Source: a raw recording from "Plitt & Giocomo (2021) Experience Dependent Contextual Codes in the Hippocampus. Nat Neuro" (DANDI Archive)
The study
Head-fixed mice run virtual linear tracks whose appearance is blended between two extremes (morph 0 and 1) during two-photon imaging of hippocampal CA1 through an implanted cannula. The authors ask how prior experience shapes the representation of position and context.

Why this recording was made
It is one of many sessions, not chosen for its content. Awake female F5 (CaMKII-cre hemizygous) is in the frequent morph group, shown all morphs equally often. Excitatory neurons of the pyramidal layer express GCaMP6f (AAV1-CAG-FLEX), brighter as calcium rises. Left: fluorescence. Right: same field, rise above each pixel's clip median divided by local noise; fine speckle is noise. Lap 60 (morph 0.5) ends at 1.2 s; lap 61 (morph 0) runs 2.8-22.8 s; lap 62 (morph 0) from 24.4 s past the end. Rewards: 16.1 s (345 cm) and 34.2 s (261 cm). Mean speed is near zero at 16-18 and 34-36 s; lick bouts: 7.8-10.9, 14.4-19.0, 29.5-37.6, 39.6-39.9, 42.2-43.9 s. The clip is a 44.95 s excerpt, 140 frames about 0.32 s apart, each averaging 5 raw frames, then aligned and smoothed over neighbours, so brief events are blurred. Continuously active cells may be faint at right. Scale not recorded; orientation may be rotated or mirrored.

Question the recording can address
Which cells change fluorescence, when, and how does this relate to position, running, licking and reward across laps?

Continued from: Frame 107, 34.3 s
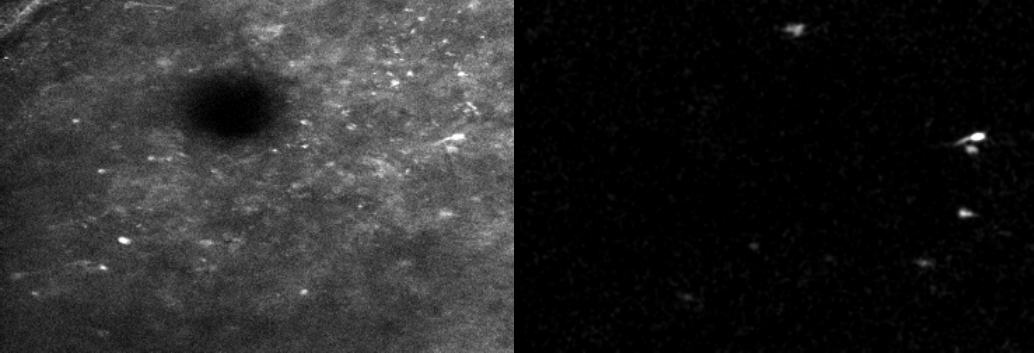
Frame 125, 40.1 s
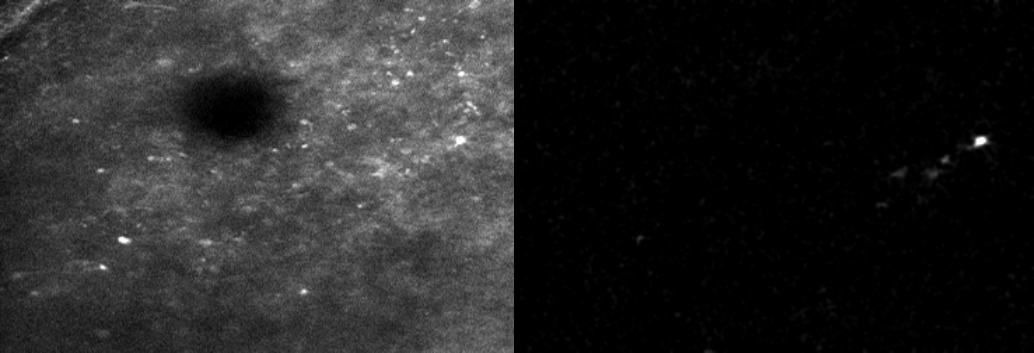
CA1 falls nearly silent while the mouse stands at the reward, then restarts with cells it had just been using. The bursting far-edge cell loses its long process by 35.2 s and is barely raised by 36.2 s, while its close neighbour and the fan cell below are lost. The first climbs again from 36.5 s, as the recorded stop ends, and the others follow by 37.2 s, the fan cell only weakly. By 38.2 s the first two are strong and the process is visible again. The mouse has moved only about 1 cm since 36 s, so activity changed while position hardly did. In other work, in-field firing falls in immobility and rises with arousal within it [PMC13400744], which would fit; reward departure could also contribute. Licking continues through the dip, so it does not sustain firing.

The lower cell seen on both sides of lap 61's stop is raised briefly at 34.6-34.9 s, just after reward, 84 cm earlier on the track. That favours a link to reward or stopping, although its lap 61 rise began before delivery. Another cell, beside the dark patch, appears at 35.2 s, so stillness or reward may recruit it briefly.

Activity then moves on: a triangular neighbour is intense by 38.5 s and fades by 40.1 s. The rounder far-edge cell now bright is slightly offset from the first, so it is probably another cell.

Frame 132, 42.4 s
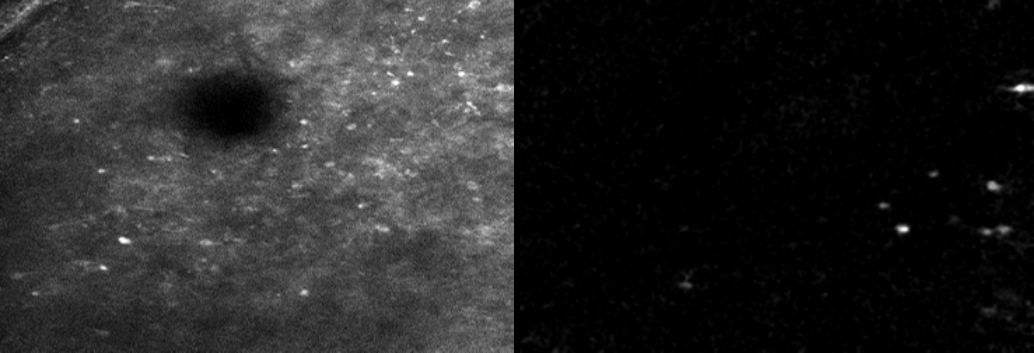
CA1 runs through a tight relay of neighbouring cells as the mouse moves on from the reward, with most of this interval free of licking. The rounder far-edge cell fades by 40.7 s as two cells below it strengthen. Of these, the triangular one is nearly lost by 41.4 s, while its partner holds longer, so they are firing separately despite starting together. The triangular one shares its site with the triangular cell that was intense at about 275-300 cm in lap 61, and the mouse is again near 290-300 cm. It fired some four seconds before reward then and six seconds after it now, so position explains this cell better than reward timing.

A compact cell climbs steadily to 41.4 s, and two more become strong between 40.7 and 41.4 s. One of them stays intense through 42.0 s, probably still firing, while the others decay. These orderly handovers fit overlapping place fields. The cells' closeness may partly reflect where the imaging plane cuts the pyramidal layer.

By 42.0 s a new set emerges nearer the field's edge, led by a cell whose elongated signal suggests calcium in a process. It lies far across the field from the long-process edge cell of late lap 61, so it is a different cell. Its rise is visible just before licking resumes at 42.2 s, though smoothing blurs that order.

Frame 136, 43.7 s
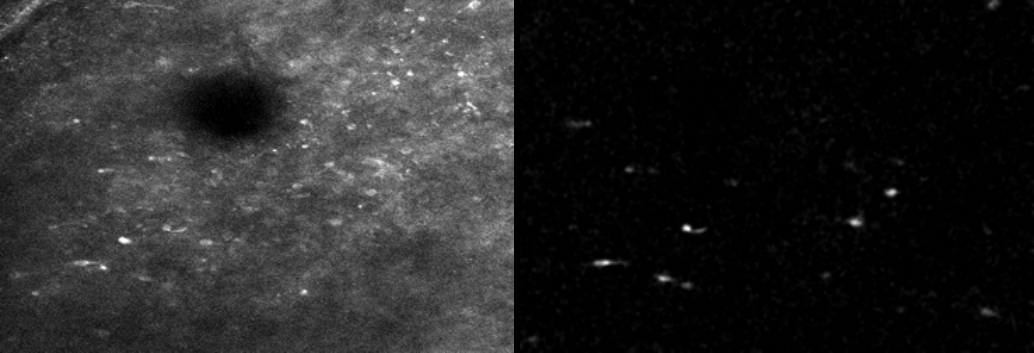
CA1 hands activity from the edge group to cells across the field, below the dark patch, all within one lick bout. The edge cell with the elongated signal stays intense until 42.7 s, then fades almost to baseline by 43.7 s. Its nearby cells also weaken, at different rates, so their firing has probably stopped or slowed.

A lower cell jumps from faint to intense by 42.7 s with short processes, consistent with a brief burst, and then declines from 43.0 s. The neighbour beside it appears at 43.0 s and is the stronger by 43.7 s, favouring two cells. Above them, a curved process shows faintly at 42.7 s, about as early as its soma, and both strengthen, so calcium probably enters the dendrite from the start of the burst. An elongated cell follows from 43.3 s, and two compact cells rise in turn nearer the middle.

Licking spans both the loss and the recruitment, so it alone cannot set their timing. Successive place fields fit better, though speed and time since reward remain possible.

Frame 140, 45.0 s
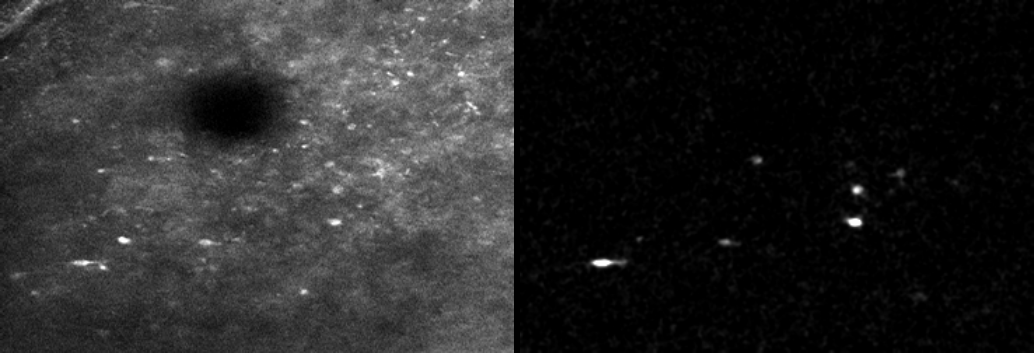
CA1 narrows its activity to two dominant cells as licking ends, then begins recruiting another small set. The lower of the two compact cells near the middle jumps to intense by 44.0 s, with fine branches radiating from its soma, so calcium has probably entered several dendrites. A strong burst or plateau potential could do this. The branches are mostly lost by 44.6 s while the soma stays intense, as expected if weaker dendritic signals clear or sink into noise first.

The cell with the curved process, the pair below it and the other compact cell are nearly gone by 44.3 s, so their firing has probably stopped. The elongated cell instead strengthens and persists, suggesting continued firing. It matches lap 61's elongated cell in site and shape, but that event ran from about 220 to 280 cm and this one lies near 350 cm, so a single fixed place field does not explain it.

By 44.6 s three more cells emerge, and the one beside the bursting cell strengthens most by 45.0 s. Licking ended at 43.9 s, so this activity does not require it. Successive place fields still fit the relay as a whole, but the elongated cell shows that individual cells need not keep their position from lap to lap.

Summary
CA1 pyramidal cells in this field worked as a sparse relay: small groups of labelled cells rose and fell at staggered times while most stayed near baseline. In other work, excitatory input and local inhibition produce such sparse, place-linked firing. Cells active late in lap 60 (0.0 s) gave way to a near-silent boundary at 2.3-2.9 s, then to successive groups through lap 61. One cell's dendrites filled with signal near 12.9-13.6 s, probably from a strong burst. Activity shrank to almost that one cell by 14.9 s, recovered before reward, and dipped again near 17.5 s in the stop. Several cells came back afterwards.

Lap 62 repeated this pattern with mostly different cells: staggered recruitment from its start, a strong burst filling a process at 33.6 s, near silence by 36.2 s and reactivation from 36.5 s. The relay continued to 45.0 s, ending with an elongated cell and a compact middle cell dominant.

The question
The movie answers partly. It shows clearly which sites change and when. Licking alone does not set the timing, because cells turned over within single bouts (7.8-10.9 and 42.2-43.9 s) and without licking (10.9-14.4 s). Reward delivery could not start activity already rising beforehand (15.8 and 33.6 s). Activity fell during both stops (17.5 and 36.2 s), but was as sparse in some running (2.3-2.9, 14.9 and 26.8 s), and the number of active cells did not track speed overall.

Position is mixed. About a dozen of the fifty to sixty sites active in each lap were active in both, with no common order of positions. Some fit position: a compact cell late in laps 60 and 61 (0.0 and 21.3 s), and a triangular cell near 275-300 cm in laps 61 and 62 (12.3 and 40.7 s). Three others, including the fan cell, fired before reward in both laps (11-14 and 30-34 s), 30-65 cm earlier in lap 62, when reward came 84 cm earlier. In other work some CA1 fields move with reward while others stay with the track [PMC12229899]. Two laps cannot settle the balance.

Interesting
1. The elongated cell of 9.1 s returns at the same site and shape by 45.0 s, about 120 cm farther along. The middle cell and the elongated structure rise together three times (3.6, 20.0 and 23.6 s), at unrelated positions. Several fields, behaviour or shared input could explain these. The site matches are secure, their meaning uncertain. Test: map these cells against position, speed and licking over all laps.

2. Dendrites brightened with strong somatic events (12.9, 33.6 and 44.0 s). Plateau-driven field formation predicts a weaker, earlier event on later laps [PMC12483510]; the fan cell's lap 62 event is weaker and about 40 cm earlier, but the earlier reward could also explain the shift. Dendritic filling is likely, plateaus speculative. Test: intracellular recording, and earlier and later laps of this cell.

3. One lower cell was raised around both rewards (15.8-16.5 and 34.6-34.9 s), at different positions. Two cells appeared during one stop each (17.5 and 35.2 s), at different sites. Reward or stopping may recruit them; confidence is low. Test: compare rewarded, omitted-reward and spontaneous stops.

